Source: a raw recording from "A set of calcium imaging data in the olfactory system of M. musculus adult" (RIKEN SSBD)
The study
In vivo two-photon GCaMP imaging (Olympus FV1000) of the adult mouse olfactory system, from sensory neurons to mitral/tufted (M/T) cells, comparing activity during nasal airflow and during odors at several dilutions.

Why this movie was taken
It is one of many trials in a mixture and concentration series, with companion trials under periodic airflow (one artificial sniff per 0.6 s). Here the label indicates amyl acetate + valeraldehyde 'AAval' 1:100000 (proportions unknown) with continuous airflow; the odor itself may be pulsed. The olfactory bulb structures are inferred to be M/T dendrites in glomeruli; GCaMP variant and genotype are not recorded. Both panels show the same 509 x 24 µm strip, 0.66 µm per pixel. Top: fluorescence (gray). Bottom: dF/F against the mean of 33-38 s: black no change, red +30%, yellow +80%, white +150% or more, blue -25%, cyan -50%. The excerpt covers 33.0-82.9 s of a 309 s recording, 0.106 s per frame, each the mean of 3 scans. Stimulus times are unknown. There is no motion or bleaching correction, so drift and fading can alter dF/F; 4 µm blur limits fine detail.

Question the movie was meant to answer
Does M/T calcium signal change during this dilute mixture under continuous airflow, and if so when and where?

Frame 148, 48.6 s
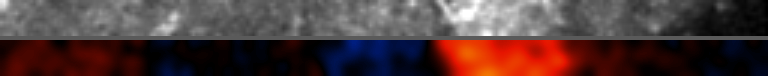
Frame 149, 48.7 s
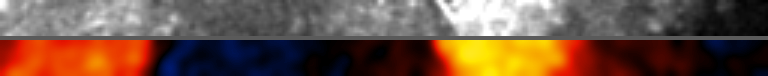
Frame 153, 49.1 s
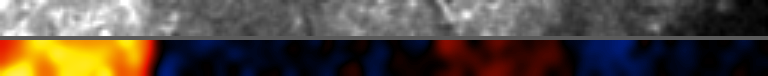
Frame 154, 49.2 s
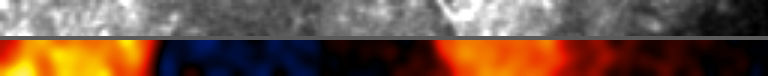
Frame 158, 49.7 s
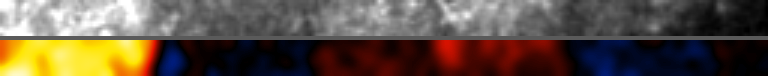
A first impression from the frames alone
M/T tufts answer dilute odor with a reproducible double volley under continuous airflow. Seen: M/T tufts in both domains rise strongly twice. The first glomerulus starts at about 48.6 and 49.2 s. The far domain peaks near 48.9 and 49.5-49.6 s. No third volley follows. My notes record the same doublet in companion trials, under both steady and periodic flow, while steady-flow trials show no 0.6 s rhythm outside the event. Continuous flow should remove sniff pacing, so something else probably packages the sensory input. Inference: pulsed odor supply, residual breathing that matters only when odor is present, or an intrinsic bulb or axon-terminal rhythm released near threshold.

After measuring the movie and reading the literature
Two odor-response bursts, probably from pulsed odor delivery
In two of two steady-airflow recordings, two mouse olfactory bulb domains answered one dilute odor presentation with two calcium bursts about 0.6 s apart, the same spacing as artificial sniffs in companion trials, so the rhythm probably came from the odor supply, although no record of the odor valve was available to prove it.

The tests that would settle the cause could not be run: no valve, odor-concentration or breathing record, no other sniff period, no blank, and one odor event per movie. What follows separates what is seen from what is inferred.

Seen. In this steady-flow movie M/T calcium in the first glomerulus rises to about +136% and +129%, with a trough of +22%; the far domain reaches +185% and +194%, about 0.13 s later. Steepest rises are 0.61-0.62 s apart. All 11 of 11 blocks in the two domains have exactly two peaks, and these are the only peaks above +50% in the excerpt. Neighbours do not rise.

Could processing create it? Averaging three scans to 0.106 s leaves about six samples per cycle and cannot turn one smooth rise into two. Clipping affects peaks, not troughs. The excerpt holds only one event and leaves out most of the 309 s, so repeatability within the recording is untested.

It repeats in the second steady-flow movie, 2 of 2, with intervals of 0.59 and 0.65 s. Both periodic-flow movies show two strong volleys 0.58-0.62 s apart. All are labelled as one strip, so this is one preparation.

Evidence against a perfect match: in 2 of 2 periodic movies the first glomerulus has a weaker third volley, absent in 2 of 2 steady-flow movies, and its shape correlates less well across conditions (0.90, against 0.98-0.99 in the far domain). Also, a small 1.67 Hz component precedes odor in this movie's first glomerulus; the other 15 of 16 steady-flow tests are below their null, whereas 16 of 16 periodic tests are above.

Inferred. The first reader listed pulsed odor, residual breathing and an intrinsic rhythm. The interval matches the apparatus's 0.6 s cycle in both domains and both steady-flow trials, so odor pulsed on that cycle under steady flow is the simplest cause, about 85%. The record warns the odor may be pulsed. The likely source, Iwata et al. 2017, is described as finding odor phase shifts lost without mechanical stimuli, a comparison that would suit sniff-timed odor; I could not open it.

In rats continuous deodorized flow gave no slow bulb rhythm, and slow patterning is cited as absent during continuous odor. The nearest opened paper shows mouse M/T cells following pulsed odor under constant carrier flow. Nothing new in kind remains if delivery was pulsed. Residual breathing and an intrinsic rhythm stay possible but would need a coincidence of period. A concentration trace, or a steady-flow trial with a different pulse interval, would decide.

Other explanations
1. Residual breathing or a pressure leak packages one odor step (about 8%). For: the 0.031 component before odor in the first glomerulus of movie 33. Against: about ten times smaller than periodic; 15 of 16 other-or-later tests in continuous movies are below null; breathing would have to match the 0.6 s machine period in 2 of 2 trials. It might matter only when odor is present, which is not excluded.
2. Intrinsic bulb or axon-terminal rhythm released by an odor step (about 5%). For: human theta-organized odor responses (opening only); the title of a cited paper on theta bursting of external tufted cells; the lack of a third volley is not decisive. Against: interval equals the external cycle in 2 of 2 trials, shared by two domains; slow patterning cited as absent during continuous odor.
3. Motion, focus, laser, or sampling artefact (<1%). Against: localized, repeated in four movies, troughs unclipped.
4. Two mixture components arriving separately (about 1%). Against: both domains show both volleys with similar sizes under both mixture labels.

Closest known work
Nearest opened: PMC9145232 (passages). Mouse M/T cells follow odor pulsed at 2-20 Hz under constant carrier flow. Same: M/T activity follows pulsed odor without flow pulses. Differs: electrophysiology, breathing mice, known valve times, 2 Hz and above. What is left as new here, if delivery was pulsed: only the imaging of two named domains in this preparation, nothing in kind.
PMC3027679 (opened, passages): tracheotomized rats, continuous deodorized flow never induced the slow LFP rhythm. Differs: rat, LFP, that control had no odor.
PMC3432043 (opened, passages): cites absence of slow patterning during continuous odor. Differs: breathing rats, secondary citation.
PMC12506969 (opened, passages): describes Iwata et al. 2017. Secondary summary only.
PMC6597857 (opened, passages): artificial inhalation with two-photon M/T imaging. Differs: single inhalations at 0.25 Hz, no steady-flow condition in passages read.
PMC13330860 (not opened; opening): human bulb theta; lead for the intrinsic rival only.

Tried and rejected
'Two volleys in all four trials': narrowed, because the first glomerulus has a weaker third in 2 of 2 periodic trials (+0.48 and +0.42 above the sniff template; raw +0.62 and +0.55). 'No 0.6 s rhythm in continuous flow': narrowed to 15 of 16 tests. Clipping as the cause: rejected, troughs are 0-1.3% clipped. Neighbour dip at x 180-300: below the lowest null window in 4 of 4 movies (-0.067, -0.057, -0.226, -0.173; periodic ones after sniff subtraction). It is seen, but inhibition, loss of the sniff response and optical causes were not separated, and it is not part of this claim. One script failed on syntax and was rerun.

